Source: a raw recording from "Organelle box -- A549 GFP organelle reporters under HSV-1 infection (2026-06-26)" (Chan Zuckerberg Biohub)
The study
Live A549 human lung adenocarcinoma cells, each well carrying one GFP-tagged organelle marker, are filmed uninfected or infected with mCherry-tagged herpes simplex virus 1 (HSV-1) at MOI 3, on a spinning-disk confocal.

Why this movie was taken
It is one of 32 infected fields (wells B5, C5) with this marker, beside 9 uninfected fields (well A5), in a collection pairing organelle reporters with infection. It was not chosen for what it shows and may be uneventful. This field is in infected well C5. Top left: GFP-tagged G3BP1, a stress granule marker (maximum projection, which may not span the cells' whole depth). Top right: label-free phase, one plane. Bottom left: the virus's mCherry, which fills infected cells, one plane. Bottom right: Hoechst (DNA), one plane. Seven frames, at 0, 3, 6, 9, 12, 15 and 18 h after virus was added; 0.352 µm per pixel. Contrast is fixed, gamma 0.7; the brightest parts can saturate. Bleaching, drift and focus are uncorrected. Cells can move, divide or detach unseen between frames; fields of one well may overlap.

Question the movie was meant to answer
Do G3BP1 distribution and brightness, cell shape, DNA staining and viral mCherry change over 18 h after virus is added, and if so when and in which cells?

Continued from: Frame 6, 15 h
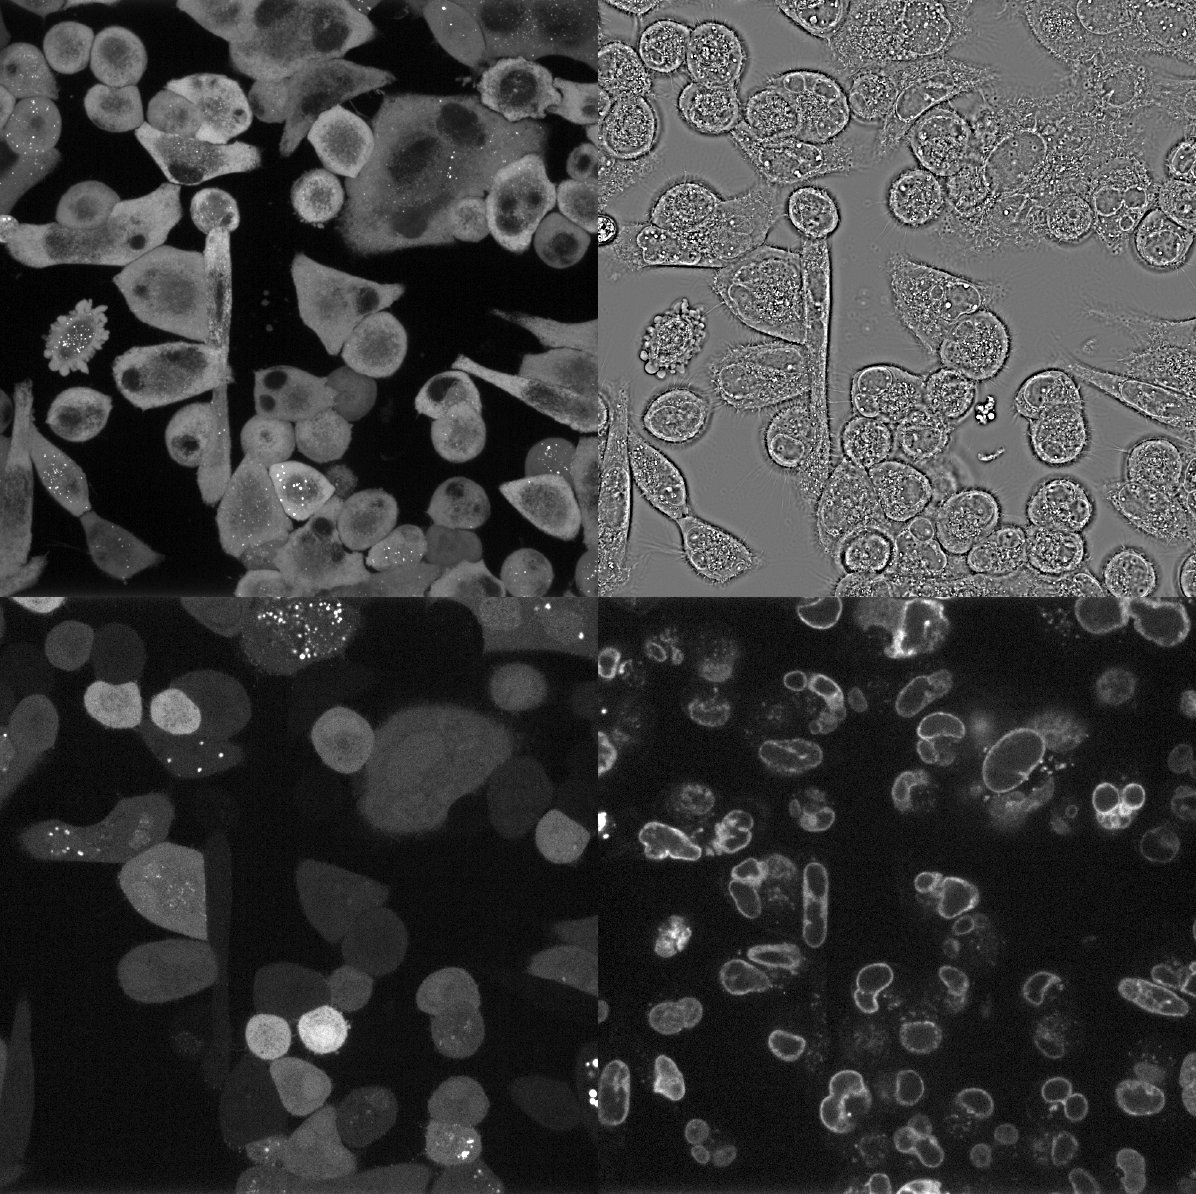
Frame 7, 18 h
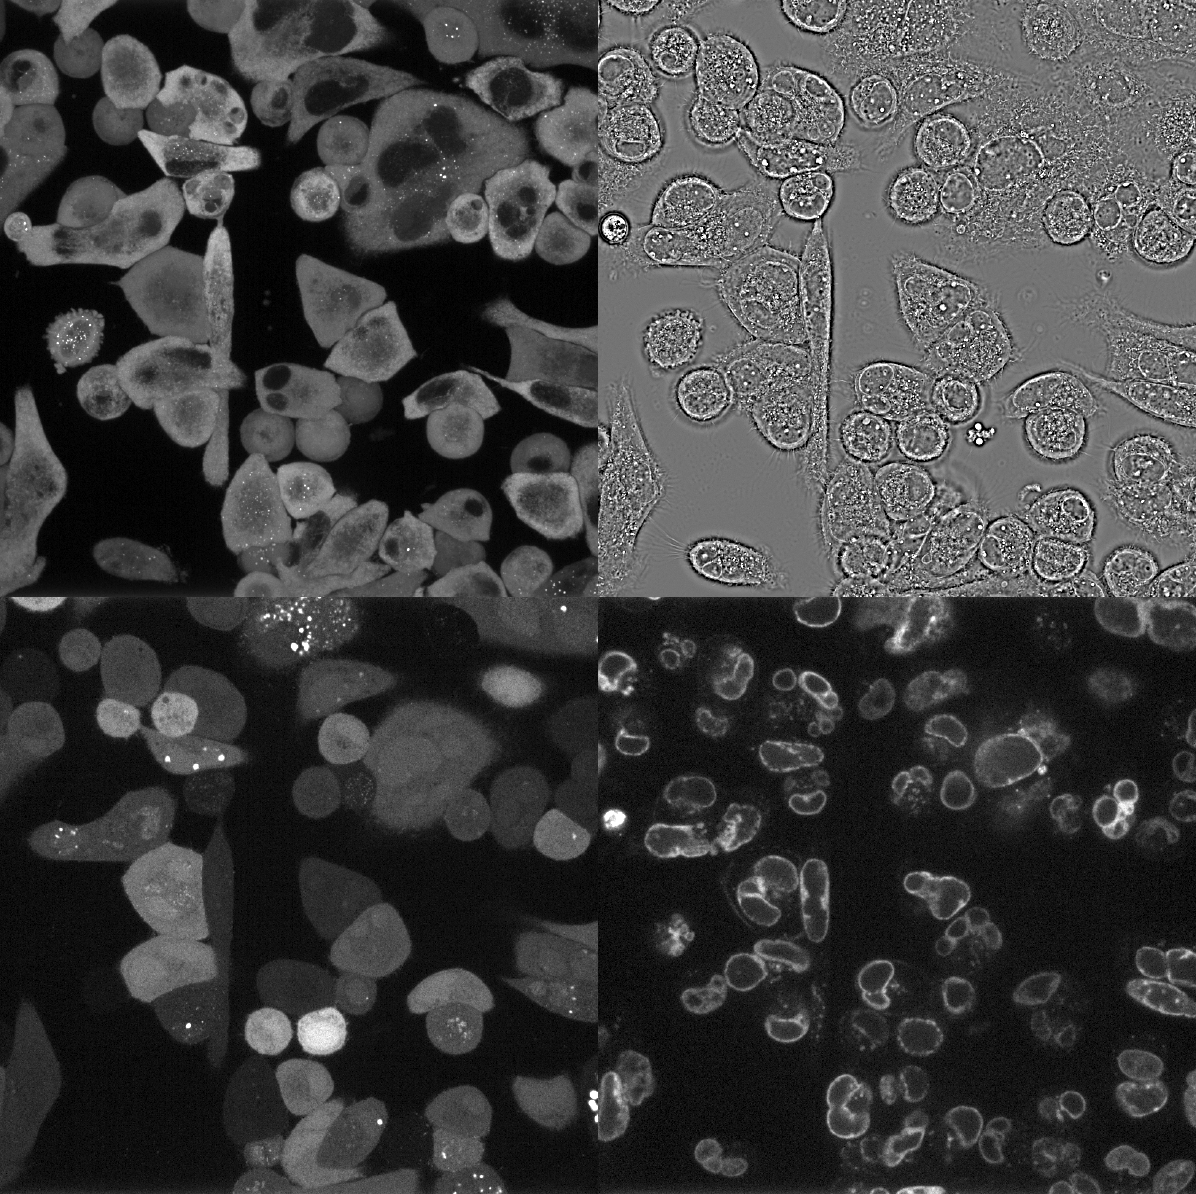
Late infection continues to deepen without wholesale destruction of the sheet. The pair left of the elongated cell gains mCherry, the lower cell more than doubling, and a spread upper cell becomes clearly positive, while the giant multinucleate cell and the brightest central pair change little. Hoechst-stained rims around dark interiors persist, consistent with sustained replication compartments.

G3BP1 loss is now catching up with the cells that lagged: the second cell of the central pair has fallen by about 40%, and both cells of the pair near the upper edge have dimmed further. It also extends beyond the strongest expressers: a moderately positive cell beside the giant cell has dimmed while rounding, and the upper cell of the left pair has dimmed while still spread, so rounding alone cannot explain the loss. Uninfected fields stay bright to 18 h, so bleaching cannot either. Reduced synthesis under viral shutoff plus turnover is plausible.

The long-tracked punctate cell keeps its granules, but they are clearly fewer; most infected cells still lack a broad stress-granule response. Several round cells have respread, including one that brightened in mCherry. mCherry foci stay prominent in the upper cell. In a small spread cell below the upper pair, each of the large foci sits on a phase-bright body without matching G3BP1, which suggests vesicles, lipid-rich bodies or dense aggregates rather than stress granules. The mCherry-negative blebbing cell has shorter blebs but keeps its puncta.

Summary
HSV-1 takes over these A549 cells one by one rather than in step. At 0 h the cells form a flat, nearly confluent sheet with diffuse, cytoplasmic G3BP1 and no mCherry. By 3 h many have retracted or rounded, and the largest loss of ground comes between 6 and 9 h. At 6 h mCherry is faintly detectable in a few round cells. It reaches about a dozen cells by 9 h, about half the cell-covered area by 12 h and most of the sheet by 15 h, and is still rising in many at 18 h. Host chromatin becomes a rim around a dark interior, hinted at by 6 h, clear at 9 h and common by 12 h, as expected if viral replication compartments push it outward (PMC6832731). G3BP1 mostly stays diffuse, so no general stress-granule response appears. Other work suggests that viral proteins restrain it (PMC6821131), although HSV-1 does induce granules in some cells at 24–36 h (PMC13431489). G3BP1 dims field-wide from 3–6 h and then falls further in strong mCherry expressers from 12–15 h, probably through host shutoff plus turnover. Most of the sheet survives and some cells respread.

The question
Largely answered. mCherry onset (6–15 h) and chromatin margination (9–18 h) are clear and largely associated. In three uninfected fields, cells stay flat apart from dividing ones, fill their gaps, keep G3BP1 brightness, show almost no rims and continue to divide. Here coverage falls from about 96% to 65%, median cytoplasmic G3BP1 falls by about 40%, and no metaphase or anaphase figure is seen. Shape change, G3BP1 loss and rims therefore go with infection, not bleaching, although the uninfected fields began sparser and all lie in another well. The later G3BP1 loss is staggered: in the brightest central cell between 12 and 15 h, in its partner mainly between 15 and 18 h, and then in other infected cells. Puncta are sparse, commoner in mCherry-negative cells at 9 h, and strong in one moderately infected cell from 12 h. Whether they are stress granules is unproven.

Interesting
1. Rounding precedes mCherry: all four clear positive cells at 6 h lie where cells were already round at 3 h. Yet some infected cells respread by 15–18 h, so early adhesion loss may be reversible. Uninfected fields do not round this way, which favours virus over handling, but a difference between wells remains possible. Test: faster imaging with an adhesion or actin reporter, mock inoculum in neighbouring wells and UV-inactivated virus.

2. Chromatin can differ within one cell. In the multi-lobed nucleus, some lobes open into dark-centred rims while others stay compact and bright at 15–18 h. In the giant cell, which goes from two nuclei to three between 9 and 12 h and so has probably fused with or engulfed a neighbour, only the largest nucleus is clearly rimmed at 12 h. Viral genomes may replicate only in the compartments they enter. Tentative, since Hoechst is one plane. Test: three-dimensional imaging with ICP8, viral-DNA and membrane labels.

3. mCherry foci appear by 6 h and become prominent in some cells without matching G3BP1 puncta. In one cell at 15–18 h each large focus sits on a phase-bright body. They could be lysosomes, lipid-rich bodies, aggregates or virus-assembly sites. Sure that foci exist and of the match in that cell, unsure of identity or whether it holds elsewhere. Test: lysosome, lipid and capsid markers, photobleaching recovery and correlative electron microscopy.

